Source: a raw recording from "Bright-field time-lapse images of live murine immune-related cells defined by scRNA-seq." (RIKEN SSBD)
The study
Single live mouse cells were filmed in bright field, then isolated by an automated cell picker and profiled by single-cell RNA sequencing, which gave each cell its type. One set covers three cell lines (T cell, leukemia, hematopoietic progenitor), the other primary blood CD4+ T, CD8+ T and B cells.

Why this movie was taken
It is one of many recordings in a collection pairing each cell's label-free images with its sequencing-defined type; it was not chosen for a particular event. This cell was typed as the hematopoietic progenitor line; the three lines were apparently imaged as a mixture (inferred from the file name). Nikon Ti2-E, 20x objective, one focal plane, 30 frames 1 min apart (0 to 29 min). Grey level is optical contrast and depends on focus; there is no fluorescent marker. The field is a 32 x 32 µm crop, enlarged 4x from 100 x 100 px (0.08 µm per pixel as shown), with fixed contrast and no frames averaged or dropped. The crop appears re-centred on the cell in each frame, so travel cannot be measured. Any other cell in view is of unknown type. No treatment is recorded; medium, temperature and substrate are unknown.

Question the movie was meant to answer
What do the shape, outline and internal texture of this cell look like over 29 min, and do they change?

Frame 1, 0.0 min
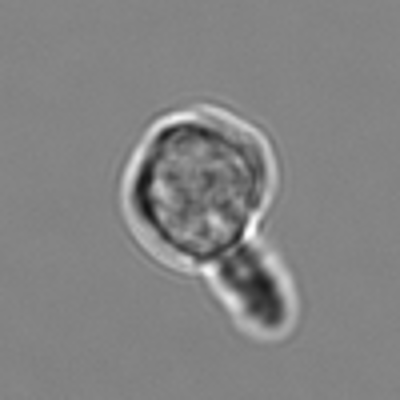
The cell is a polarised hematopoietic progenitor: a rounded body about 10-12 µm across, with a thick, blunt appendage about 7-8 µm long joined to one side. No marker separates the compartments; contrast comes from refraction and focus. The mottled interior probably combines a large nucleus, which fills much of a progenitor's volume, with overlying organelles. The outline is set by the plasma membrane and the actin-myosin cortex beneath it. In other blood progenitors and leukocytes, actin polymerisation pushes out a front, while RhoA-driven myosin contraction gathers membrane and organelles into a rear stalk, the uropod.

The appendage fits a uropod: it meets the body at a slightly pinched neck and has dense, granular contents. A thin, less textured rim on the body's upper and right flank may be organelle-poor cytoplasm spreading beyond the nucleus. Still, a large protrusion, or a small cell or fragment stuck to the body, could look the same in one focal plane, and one frame cannot show direction of movement.

The continuous outline and textured interior give no obvious sign of lysis or fragmentation. With no treatment recorded, the movie probes spontaneous shape dynamics: whether the appendage bends, shortens and exchanges material with the body, as a living uropod should, or stays passive.

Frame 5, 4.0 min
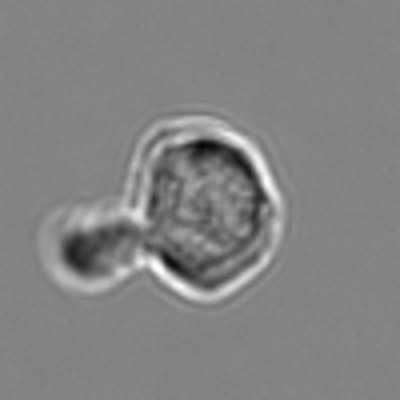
The progenitor is actively reshaping itself: its uropod-like appendage swings about 90-100° around the body, mostly in the first two minutes, and then holds its new side. Between minutes it shortens, lengthens and curves, and by 4 min it is blunter, with a blurred end that has probably lifted out of focus. At 2 min the neck widens and merges smoothly with the body, which favours an extension of this cell over an attached neighbour, without proving it. Either the whole cell turned or the cortex relocated the stalk; the shifting texture offers no landmark to decide.

The body's edge turns over just as fast. Thin, smooth margins flank the granular interior at 1 min, largely disappear by 2 min, then re-form beside the neck and, by 4 min, on the far side too. These are probably actin-driven lamellae or blebs, formed and withdrawn as protrusion competes with myosin contraction. The continuing remodelling argues for a live, contractile cell.

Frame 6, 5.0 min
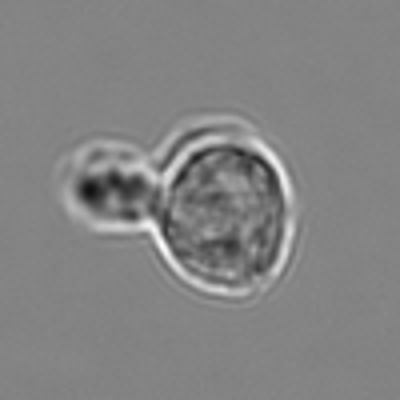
The progenitor rounds up its main body while keeping its protrusion, as if cortical tension has risen and smoothed out the corners. The angular outline of 4 min becomes an even oval, and the smooth margin on the side away from the stalk is mostly withdrawn. The margin beside the neck persists along the body's upper flank, so retraction is local rather than cell-wide. Myosin contraction outpacing actin protrusion on one side would do this within a minute, although a roll of the cell could also hide a margin.

The uropod-like stalk swings a further 30° or so, reversing its downward tilt, and now shows discrete dense granules, probably organelles or vesicles, partly because it has come back into focus. A pale margin also flanks its upper side, perhaps thin cytoplasm. The body's contents now end in a rounded border at the neck, consistent with a nucleus kept out of the stalk. That sharper boundary keeps an attached small cell possible.

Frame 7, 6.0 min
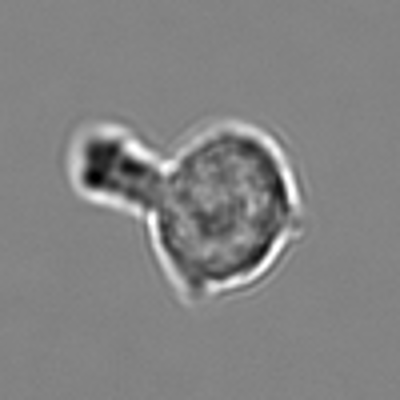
The progenitor draws in its thin margins and tightens its stalk, and its body turns from an oval into a more angular shape. The smooth margin along the body's upper flank is withdrawn within this minute, as is the pale one beside the stalk. The stalk narrows while keeping roughly its length, and tilts a further 20-25° in the same direction. Cortical contraction could do this, although a roll of a flattened stalk would also make it look thinner.

The rounded border that closed off the neck at 5 min is gone, and mid-grey cytoplasm now runs from body into stalk. That weakens the attached-cell reading and again favours a uropod-like extension. The darkest granules stay toward its far end, so no transfer into the body is evident.

Two small points now stand out with straighter membrane leading up to them. One lies directly opposite the stalk and barely clears the edge; the other is about a quarter-turn from the stalk's attachment and reaches about 1.5 µm beyond the rounded body. They are probably actin microspikes or retraction fibres left at adhesions as the edge pulls back; one frame cannot separate these.

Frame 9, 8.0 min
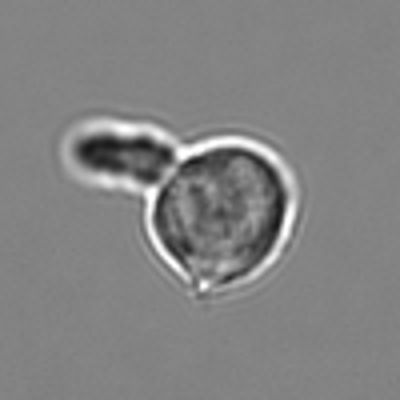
The progenitor rounds its body while the stalk becomes more sharply set off from it. By 7 min the body is a smooth oval, and by 8 min it is nearly circular apart from one point. The stalk's attachment shifts a further 20° or so around the body, in the direction it has moved since 4 min, yet by 7 min the shaft has tilted back about 30° the other way. A flexible neck fits these opposed movements better than rotation of the whole cell alone. The stalk also lengthens slightly, by less than 1 µm.

By 8 min a pale seam crosses the neck where cytoplasm looked continuous at 6 min. A constricted cortical neck, a stalk lifted out of the body's focal plane or two separate membranes could give this seam. It is weak evidence for a second cell: in a leukemia cell filmed in the same collection, a rear lobe that repeatedly merges with the body also shows a neck border in some minutes and not in others.

The edge stays active. Both points are gone at 7 min, when a faint thin margin lies beside the neck, and at 8 min one sharp point, about 1 µm long, stands roughly 110° around from the stalk. This probably reflects microspikes being withdrawn and regrown, although rolling could hide and re-expose a retraction fibre. The dark crescent inside the body at 7 min largely disperses by 8 min, so organelles shifted or the cell turned.

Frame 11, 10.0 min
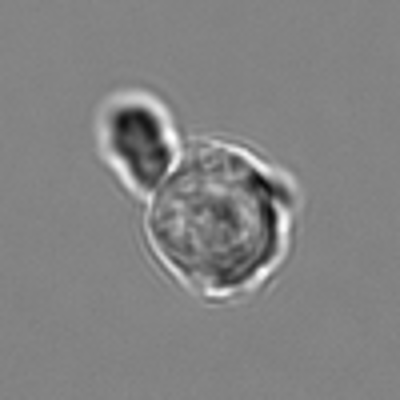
The progenitor's body keeps remodelling its edge while the stalk pivots at its neck. By 9 min the stalk looks shorter and its end blurs, probably because it tilted out of the focal plane. By 10 min its long axis swings about 55-60° at a nearly fixed attachment site. Simple in-plane rotation of the whole cell would have carried that site around the body, so a flexible neck explains this swing better.

A boundary still crosses the neck in both new frames, and at 10 min the stalk tapers onto the body. A tightly constricted uropod neck, or an attached cell or fragment, could look like this. The stalk's dense core is only about 3 µm wide, too small for an intact cell of the progenitor's size, so a separate partner would more likely be a fragment.

The single point is gone by 9 min and another stands farther around the edge. By 10 min a blunt, dense projection about 2 µm long bulges beyond that site, and a pale, sparsely granular margin opens beside the neck. Local actin-driven protrusion, or blebs where the cortex weakens, could produce these, but one moving projection cannot be distinguished from successive ones.

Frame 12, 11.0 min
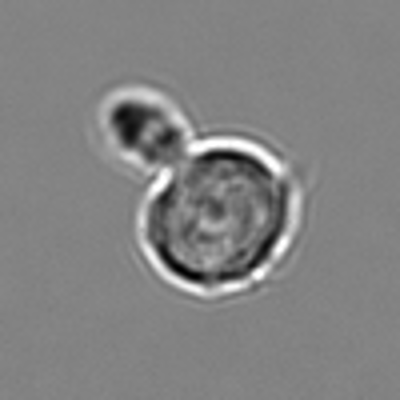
The progenitor's body rounds up and draws in its edge specializations, consistent with a rise in cortical tension around most of the surface. The blunt projection is gone except for a faint trace outside the edge, and the sparsely granular margin beside the neck has been replaced by a sharply refracting border. The body is now nearly circular, about 11 µm across. A myosin-tightened cortex would steepen the edge this way, although a small focus shift could also strengthen the border.

The stalk tilts about 20-30° to point more directly outward, at similar length. The boundary across its neck has disappeared: the bright edge stops on either side and grey, cytoplasm-like material spans the gap. This again favours a uropod-like extension, but overlap of two cells could hide a membrane. Granules now lie nearer the neck while the densest material stays at the far end, so contents have rearranged or come into focus; transfer into the body is not shown.

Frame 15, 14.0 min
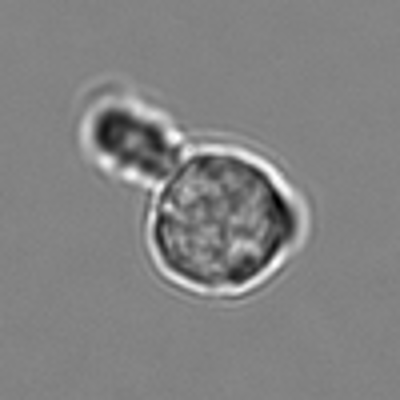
The progenitor now holds its stalk nearly still while protruding at changing places on the body. The stalk keeps its attachment and tilts only slightly, so the earlier swinging has paused. On the opposite half of the body, a small ragged projection breaks the edge at 12 min. It is gone by 13 min, when a blunt corner stands on a neighbouring flank, and by 14 min a dense bulge about 4-5 µm wide and 1 µm high has appeared elsewhere on the half facing away from the stalk. These are probably short-lived blebs or actin-driven protrusions, each withdrawn as the next forms, although rolling could move one structure around the outline.

A boundary reappears across the neck, faint at 12 min and by 14 min an arc continuous with the body's edge. The gap at 11 min was thus brief. A border that opens and closes this fast could be a reversibly constricted neck or changing overlap, so it does not decide between a uropod and an attached cell or fragment. A dark clump sits beside the neck at 13 min, then the stalk's contents form a ring around a paler centre, so they shift or turn without visibly entering the body.

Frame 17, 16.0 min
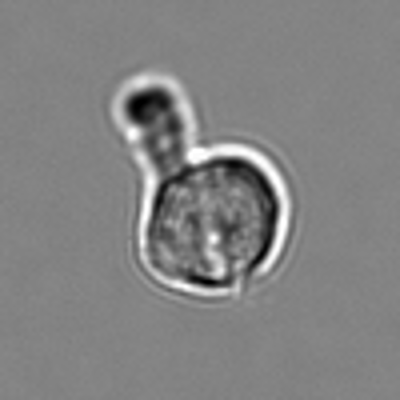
The progenitor's stalk bends along its own length and then swings about 40° around a nearly fixed attachment site, ending its pause. At 15 min the outer half is kinked relative to the base. By 16 min the stalk is straighter and slimmer near the neck, with its darkest contents gathered at the far end. Uneven cortical contraction along the stalk could bend it this way, although drag or tilting could contribute. The kink shows that it is deformable and argues against a rigid passive fragment, but a uropod or a small living cell would both bend.

A border still crosses the neck, pale at 15 min and dark at 16 min, while one flank of the stalk now runs smoothly into the body's outline. Attachment and continuity therefore remain unresolved.

The body withdraws its dense bulge by 15 min and becomes rounder. By 16 min a fine projection, about 1 µm, interrupts the edge opposite the stalk, probably a microspike or retraction fibre. Refractile spots appear inside near it, perhaps vesicles or a surface fold.

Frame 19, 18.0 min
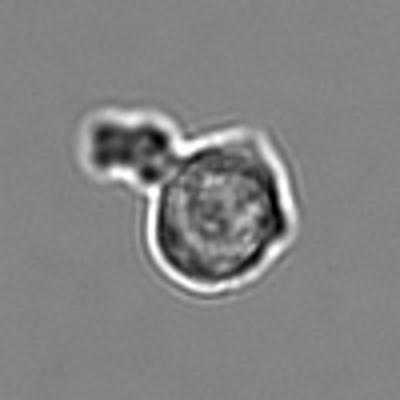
The progenitor keeps pivoting its stalk at the neck while its opposite side spreads a thin, angular margin. The stalk swings about 50°, faster in the second minute, yet its attachment site barely shifts around the body, again pointing to a flexible joint rather than whole-cell rotation. Its contents separate at 17 min into a dark tip and a ring-like compartment near the body. By 18 min the stalk is slightly shorter and two-lobed, with a shallow waist. Uneven cortical constriction could bead it this way, although tilting would alter its apparent length and texture. The body's border still crosses the neck, so a uropod and an attached small cell remain unresolved.

Away from the stalk, the fine projection gives way at 17 min to a pale margin stretched straight between two ragged corners, and by 18 min to one thin and one dense corner. Actin-driven spreading held at a few adhesions or stiff points probably makes these straight edges. The granular interior stays rounded inside the thin corner, consistent with the nucleus and organelles being left out of it.

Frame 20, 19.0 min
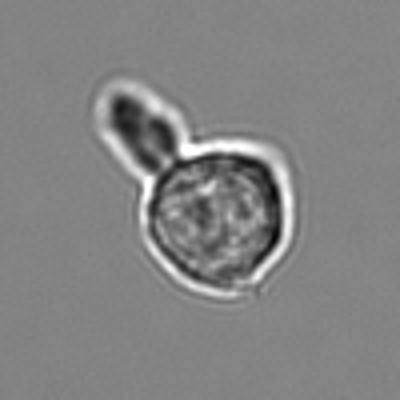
The progenitor rounds up again, withdrawing the thin and dense corners it had spread by 18 min. The granular interior now nearly fills the body out to an evenly dark, steep border, as expected if thin margins are pulled in under a tightening myosin cortex. A roll could instead hide the corners, and the reshuffled internal texture leaves that open. At the pole opposite the stalk, the edge breaks at a tiny ragged point where straighter membrane segments meet, probably a microspike or a retraction fibre left by the withdrawal.

The stalk swings another 35-40° around a nearly unmoved attachment site. It loses its two-lobed waist, becoming a slimmer, tapered form of similar length, so the beading was transient or partly a matter of viewing angle. Its dense contents now lie at the tip and along both flanks of a pale centre. The body's dark border runs across the neck with a pale spot outside it. A constricted uropod neck and two separate compartments could both look like this.

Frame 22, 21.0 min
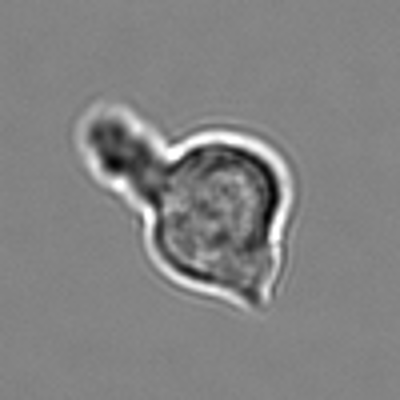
The progenitor stretches the body pole away from its stalk into a tapered protrusion, shifting from rounding to local extension. By 20 min the body is wedge-shaped, with a thin margin on the flank near the neck and a ragged projection, about 1-1.5 µm, at the narrow end. By 21 min that margin has mostly gone and a cone just under 3 µm long reaches beyond the rounded body. Its grey, finely granular cytoplasm ends in a dense tip, so cytoplasm probably enters while the nucleus stays behind. Actin-driven extension could build the cone, but an adhesion or tether pulling on the cell would also taper it; the projection moves about 40° around the edge between the two minutes, so it may not be one persistent structure.

The stalk swings about 20° by 20 min, then swings little more. It is briefly club-shaped, with dense contents ringing its swollen head; by 21 min its neck broadens and grey material spans the junction. This is what a uropod-like extension sharing cytoplasm with the body would show, though overlap remains possible.

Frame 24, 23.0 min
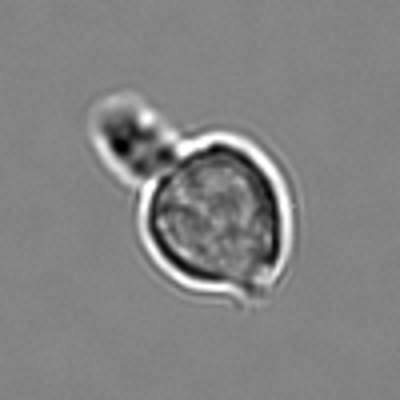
The progenitor withdraws most of the cone opposite its stalk and rounds its body into a teardrop. By 22 min the cone is a broad, blunt lobe with a dense, uneven border; by 23 min only a short, ragged tip remains, with a refractile spot at its base and a faint trace outside. The dark border steepens around the rest of the body. Myosin contraction pulling cytoplasm back would explain this, with the tip left as a retraction fibre or a collapsed membrane fold. The short life of the cone argues against a sustained leading edge, although a roll could foreshorten it.

The stalk swings about 20° and returns, ending slightly shorter and stouter, with discrete dense granules and a blurred far end, so it probably contracted, tilted or both. The body's border crosses the neck again at 22 min, with a pale seam outside it, and largely persists at 23 min. The continuity at 21 min was therefore transient, as it would be if a uropod neck constricts reversibly or if two overlapping bodies shift.

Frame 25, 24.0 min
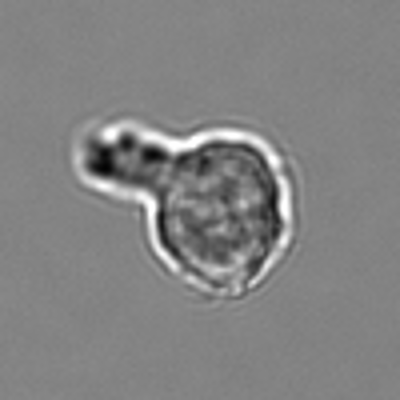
The progenitor relaxes from its steep-edged teardrop into a more angular form, spreading thin cytoplasm at the pole opposite its stalk. The dark border thins, and the granular interior ends in a rounded contour short of the membrane there, as expected if the nucleus and organelles stay out of a thin margin. Nearly straight edges meet at a small ragged point, and a slight corner appears on the adjoining flank. Lower cortical tension with local actin-driven spreading, perhaps held at adhesions, could produce this; a small focus change could also soften the border. The protruding tip of 23 min is mostly withdrawn or folded in.

The stalk swings about 30°, while its attachment shifts roughly 15° around the body. It becomes slimmer at similar length, with dark granules at its end and along one flank. The border across the neck has largely gone, and grey material runs into the body under an unbroken outer outline. This fits a uropod-like extension, but such continuity has been brief before and overlap could mimic it.

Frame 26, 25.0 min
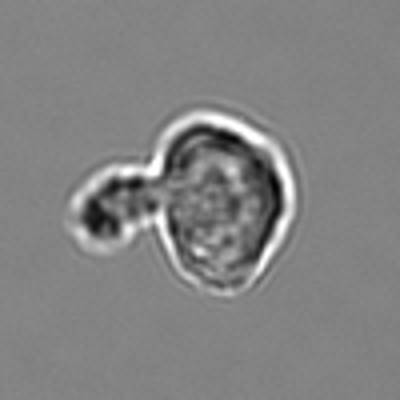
The progenitor elongates into an egg shape and smooths its outline. The ragged point opposite the old stalk position becomes a blunt, rounded pole, still lined by thin cytoplasm with a refractile spot at its inner edge. Around the broad end and the flank opposite the stalk, the border darkens and thickens, with concentric arcs beneath it. Renewed cortical tension there could steepen the edge, and the arcs may be membrane folds or organelle-poor cytoplasm around the nucleus, though a small roll or focus shift could add to both.

The stalk swings about 40° and its end curves further. Its attachment also shifts roughly 20° around the body while the narrow pole hardly moves, so neither a fixed pivot nor rigid in-plane rotation fits alone; the neck or cortex probably deformed. The neck narrows, yet grey material still spans it. This second successive frame of continuity modestly favours a uropod-like extension, although overlap remains possible. The densest granules stay at the tip, so no transfer is evident.

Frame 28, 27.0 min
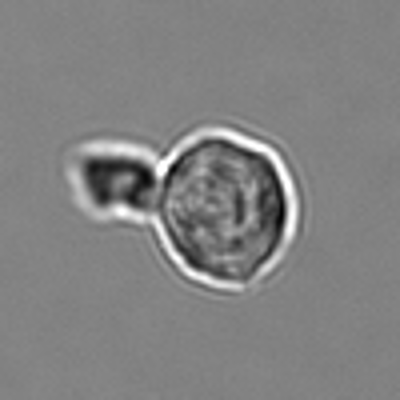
The progenitor goes through another quick cycle of spreading and rounding, so its cortex is still remodelling. By 26 min a thin-margined corner projects on the side opposite the stalk, joined to the lower pole by a concave edge, while the granular interior stays rounded inside it. Actin-driven spreading between adhesions or stiff points could produce this. By 27 min the corner is withdrawn and the body is a compact oval with an even border and only a small point at the lower pole, consistent with myosin contraction, although a roll could also hide the corner.

The stalk swings back about 40° around a nearly fixed attachment. It straightens, with granules spread along it, then becomes stouter and blurred at similar length, with dense contents around a pale centre; it probably changed shape, tilted out of focus, or both. The body's border crosses the neck again by 27 min, with a grey seam outside. The neck has thus closed after a run of open frames, which a uropod constricting reversibly or a shifting overlap could each produce.

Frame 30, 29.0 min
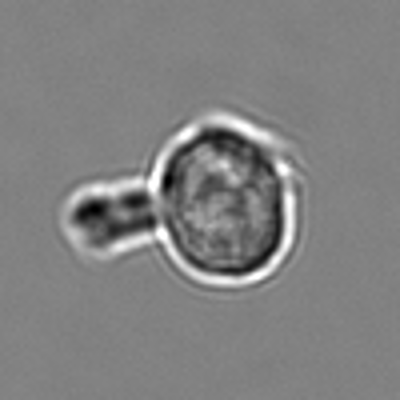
The progenitor ends the recording still reshaping its edge and pivoting its stalk, with neither signs of lysis nor a settled leading edge. By 28 min the small point at the lower pole is gone and the body tapers toward the stalk, with a blunt, dark-edged corner on the opposite side. By 29 min that corner rounds off, while a fine ragged projection breaks the adjoining upper flank. Local actin protrusion and myosin-driven retraction probably alternate here, although rolling could move one structure around the outline.

The stalk swings about 25-30°, shortens slightly by 28 min, then becomes straighter and slimmer. Its attachment shifts modestly, so the body may also have turned or deformed. Dense contents line both flanks and remain darkest at the tip. The border across the neck is clear at 28 min but fades by 29 min under a pinched junction. After 29 min, a uropod and an attached small cell remain unresolved; membrane or cytoplasmic labels would be needed.

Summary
The progenitor stays rounded, about 10-12 µm across, while repeatedly reshaping its edge and carrying a flexible appendage about 6-8.5 µm long. Its cortex probably alternates between local actin-driven spreading and myosin-driven retraction, because thin margins, corners and points form and vanish within one to a few minutes. The broadest margins appear at 1-5 min and are largely gone by 8 min. The body is roundest at about 8-9, 11, 13, 19 and 27 min. In between it spreads an angular margin (17-18 min), extends a cone just under 3 µm long (21 min) that is mostly withdrawn by 23 min, and forms a thin corner (26 min). The granular interior stays rounded inside these margins, as expected if the nucleus is left out of them.

The appendage swings about 90-100° around the body by 2 min. Its attachment then shifts another 70° in the same direction between 4 and 9 min, stays within about 25° until 23 min while the shaft pivots on it, and moves back about 50° by 29 min. The shaft pauses at 12-14 min and bends at 15 min. A uropod fits best, because the neck is at times continuous with the body and the appendage is too small for an intact cell like this one; an attached fragment or small cell is not excluded. Rolling or focus shifts could contribute throughout.

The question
The movie answers this partly. The basic form, a round-to-oval body with one blunt appendage, lasts from 0 to 29 min, but its details change every few minutes. The outline goes from nearly circular (9 min apart from a point, 11 min) to tapered (21, 23 min) to compact oval (27 min), with ragged points at 8, 16, 23 and 29 min. The interior stays mottled and its pattern reshuffles, whereas the appendage usually keeps its densest material near the far end. No lysis, division or detachment occurs. One unlabelled focal plane cannot separate deformation from rolling, identify organelles or prove that the appendage belongs to this cell, and re-centring hides migration.

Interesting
1. The neck border comes and goes: clear at 8, 19 and 28 min, weak or absent at 6, 11, 21 and 24-25 min. A leukemia cell in the same collection has a rear lobe that behaves the same way, so a border does not by itself show two cells. Three other movies of this progenitor line showed no such appendage, so it is not a constant feature of the line. A reversibly constricted uropod neck is my moderate preference. Membrane dye, z-stacks and photobleaching of cytoplasmic GFP in the appendage would show whether cytoplasm is shared. If it is a separate body, picking both could also mix their RNA.

2. Points and corners usually arise on the half facing away from the appendage, some within about 25° of directly opposite (16, 19, 23, 29 min), others only 110-125° away (8, 20, 27 min). From 19 to 25 min the point or tapered pole keeps roughly the same orientation while the appendage's attachment moves about 35°. A recurring adhesion may therefore explain it better than a front-rear axis tied to the appendage. Confidence is low. LifeAct with a myosin reporter, on adhesive versus non-adhesive substrates, would test it.

3. The appendage pivots about a nearly fixed attachment (10, 16-19 min). The pivoting is fairly secure, its cause is not: cortical contraction or drag. Blebbistatin or a ROCK inhibitor, compared with controlled flow, could separate these.

